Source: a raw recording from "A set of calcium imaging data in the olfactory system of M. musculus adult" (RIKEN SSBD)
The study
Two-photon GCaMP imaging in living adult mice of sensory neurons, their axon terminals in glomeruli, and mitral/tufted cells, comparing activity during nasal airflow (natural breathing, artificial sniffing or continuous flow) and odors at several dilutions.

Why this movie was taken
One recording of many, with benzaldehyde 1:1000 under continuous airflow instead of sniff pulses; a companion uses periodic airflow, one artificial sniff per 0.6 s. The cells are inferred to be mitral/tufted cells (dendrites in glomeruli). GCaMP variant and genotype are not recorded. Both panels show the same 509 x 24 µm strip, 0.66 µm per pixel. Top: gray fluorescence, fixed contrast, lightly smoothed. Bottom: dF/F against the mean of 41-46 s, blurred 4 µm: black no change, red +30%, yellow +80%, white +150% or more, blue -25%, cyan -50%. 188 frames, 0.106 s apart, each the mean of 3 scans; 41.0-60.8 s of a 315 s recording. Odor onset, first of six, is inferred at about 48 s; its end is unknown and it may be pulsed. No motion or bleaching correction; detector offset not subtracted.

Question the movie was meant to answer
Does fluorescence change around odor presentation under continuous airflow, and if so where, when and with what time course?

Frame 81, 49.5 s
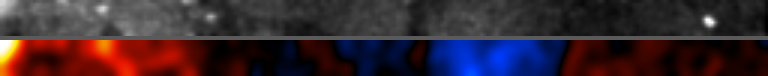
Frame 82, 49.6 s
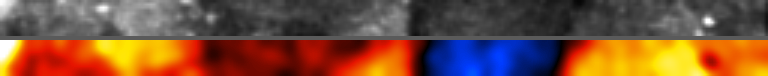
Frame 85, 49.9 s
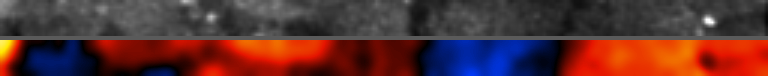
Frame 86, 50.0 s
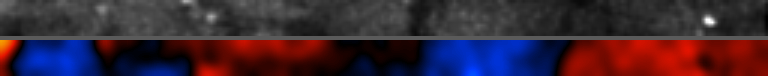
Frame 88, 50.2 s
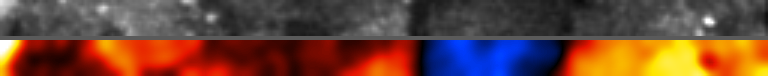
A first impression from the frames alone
One glomerulus is suppressed through both odor-associated bursts, then turns to excitation while its neighbours decay. Seen: from 49.4 s this glomerulus falls to about -15% (locally -25%) within sharp borders. It stays low through the 49.6 s burst, the quiet phase at 50.0 s and the 50.2 s burst. It reaches its mean by 50.6 s and +20-30% by 50.8-51.4 s, while the two left glomeruli pause and the dim region is low. The fall is not later than the first excitation in the strip, and its recovery does not follow its neighbours' bursts. That fits poorly with inhibition relayed only from the imaged glomeruli. Inference: possible causes are reduced sensory release followed by delayed drive, inhibition from glomeruli outside the strip, or an odor or flow step that first removes tonic airflow drive. The notes report that the companion recording of this field shows a similar early suppression, so chance is less likely.

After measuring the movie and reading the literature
Odor briefly silences one air-activated glomerulus
In one mouse recording field, benzaldehyde silenced one glomerulus, a cluster of nerve endings that normally follows each puff of air, for about 1.2 seconds while neighbours fired strongly; this was seen once under steady and once under pulsed airflow, and the cause is untested.

The tests that would settle the cause cannot be run on these files: no sensory-terminal or glutamate signal, no GABA block, no blank, and one of six presentations per recording. What follows is a confirmed observation with an untested mechanism.

Under continuous flow, the glomerulus right of the dark gap (G5) falls to about -28% in frames 80-90, stays low through both bursts of its neighbours, crosses zero at 50.60 s and reaches +34 to +49% in frames 94-99. None of 146 overlapping 12-frame windows elsewhere in the clip falls below -0.2. Its neighbours rise as it falls, and measured lateral movement is below one native pixel. Averaging and smoothing blur the event but could not create opposite signs next to each other.

The companion recording of the same field, with one sniff per 0.6 s, repeats the suppression. All 13 pre-odor sniffs raise G5 by +0.27 to +0.51; the two at odor onset reach only -0.22 and -0.02; the next gives +0.41. G5 is also the most sniff-modulated of five glomeruli. So the suppression occurs in 2 of 2 presentations, lasting about 1.1-1.3 s. The strong later excitation occurs in only 1 of 2.

Is it one glomerulus? Under continuous flow nearly so: G5 has an 11-frame run below -2 SD, G1 has 3 frames, six other regions none. In the companion the edge, G1 and G2 also undershoot their expected rhythm after their own excitation, while G3, G4 and the right-hand regions do not. This is selective, and may be adaptation in those three.

The first reader doubted inhibition from the imaged glomeruli because of timing. Timing does not decide: the first excitation and G5's fall lie within one 0.106 s frame, and recovery begins as the second burst wanes. However, inhibition simply proportional to the bursts fits poorly.

I still favour bulbar inhibition overriding airflow drive, at about 50%. Reduced sensory input is close behind at 33%, because published imaging found suppressed mitral/tufted calcium usually accompanied by suppressed glutamate signal. A flow transient (12%) gains from small drops in G1, G4 and dim before the bursts, but G3 and G4 fire strongly on the very sniff that fails in G5.

Suppressed and biphasic mitral/tufted glomeruli are well known; the nearest paper opened is PMC8059884. What remains is the two-sniff failure seen under both flow modes, in one glomerulus of one field. The probable source paper could not be opened and may plot it.

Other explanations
1. Reduced sensory input: benzaldehyde lowers release from this glomerulus's sensory neurons or blocks their airflow response. For: onset within a frame of the first excitation; in PMC8059884 suppression is usually present in glutamate too. Against: ends after about 1.2 s while the dim region stays active, and turns to excitation under steady flow; a slowly changing odor concentration could still give this. About 33%.
2. Flow or valve transient removing airflow drive. For: starts at stimulus onset; in frames 73-79 of the main movie G1, G4 and dim averaged -9 to -10%, about 2-3 SD of 7-frame means. Against: in the companion G3 and G4 fire at +1.4 and +1.7 on the very sniff that fails in G5; G5's own mean in frames 73-79 (-8%) is ordinary. About 12%.
3. Inhibition only from the imaged glomeruli: part of the preferred reading. Timing does not exclude it at 0.106 s, contrary to the first reader; in the companion, suppression outlasts the single burst by about one sniff, and the proportional model fits poorly.
4. Motion, focus, gain: about 3%.
5. Chance: about 2%; repeated once, but only two presentations.

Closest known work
Nearest opened: PMC8059884 (passages read), mitral/tufted calcium and glutamate imaging in mouse glomeruli. Same: suppressed glomeruli beside excited ones (suppressive components in 17% of significant calcium responses under anesthesia, 21% of glomerulus-odor pairs awake) and biphasic glutamate signals (3.5%). Left as new, in the passages read: failure of exactly two airflow-locked peaks at odor onset, with similar timing under steady and pulsed flow, in one glomerulus.
PMC6597857 (passages read): inhalation-linked suppression in 9% of mitral and 2% of superficial tufted responses; cites Economo 2016 for more at 2 Hz artificial inhalation. Differs: cells, slow inhalation.
PMC11908152 (passages read): suppressed and suppressed-then-excited mitral/tufted glomeruli, benzaldehyde included; the switch is across concentration, not time.
PMC13116878 (passages read): airflow-dependent basal glomerular activity, said to allow graded decreases to odor.
PMC3027679 (passages read): imposed airflow in rat; cites continuous mitral firing under continuous flow.
PMC7335155 (passages read): antagonism in sensory neurons with odor mixtures.
PMC6397952 (passages read): nothing matching.
PMC4219419 (passages read): diverse slow mitral-cell temporal responses; no airflow comparison.
Economo 2016 and Inagaki 2020: citations only, not opened.

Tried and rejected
- Inhibition proportional to an exponentially filtered edge, G2 or dim trace: R2 0.19-0.51, against 0.67 for a box chosen afterwards. Counts somewhat against simple burst-driven inhibition.
- Inhibition across all glomeruli: 4 of 8 regions in the companion, 2 of 8 in the main movie (one only 3 frames), so not general.
- Spatial match of dip and airflow map (r = -0.96): uninformative, since resting brightness gives -0.97.
- Residual 0.6 s rhythm in the main movie as the cause of its two bursts: 2 of 10 uncorrected tests below 0.05; not supported.
- G5 falling before any excitation: its first crossing of -2 SD (48.73 s) belongs to a separate small dip; not accepted.
- Timing kept through the suppression as a neural property: dropped, because the pump sets it.
- Motion, gain, repeated frames: no support.

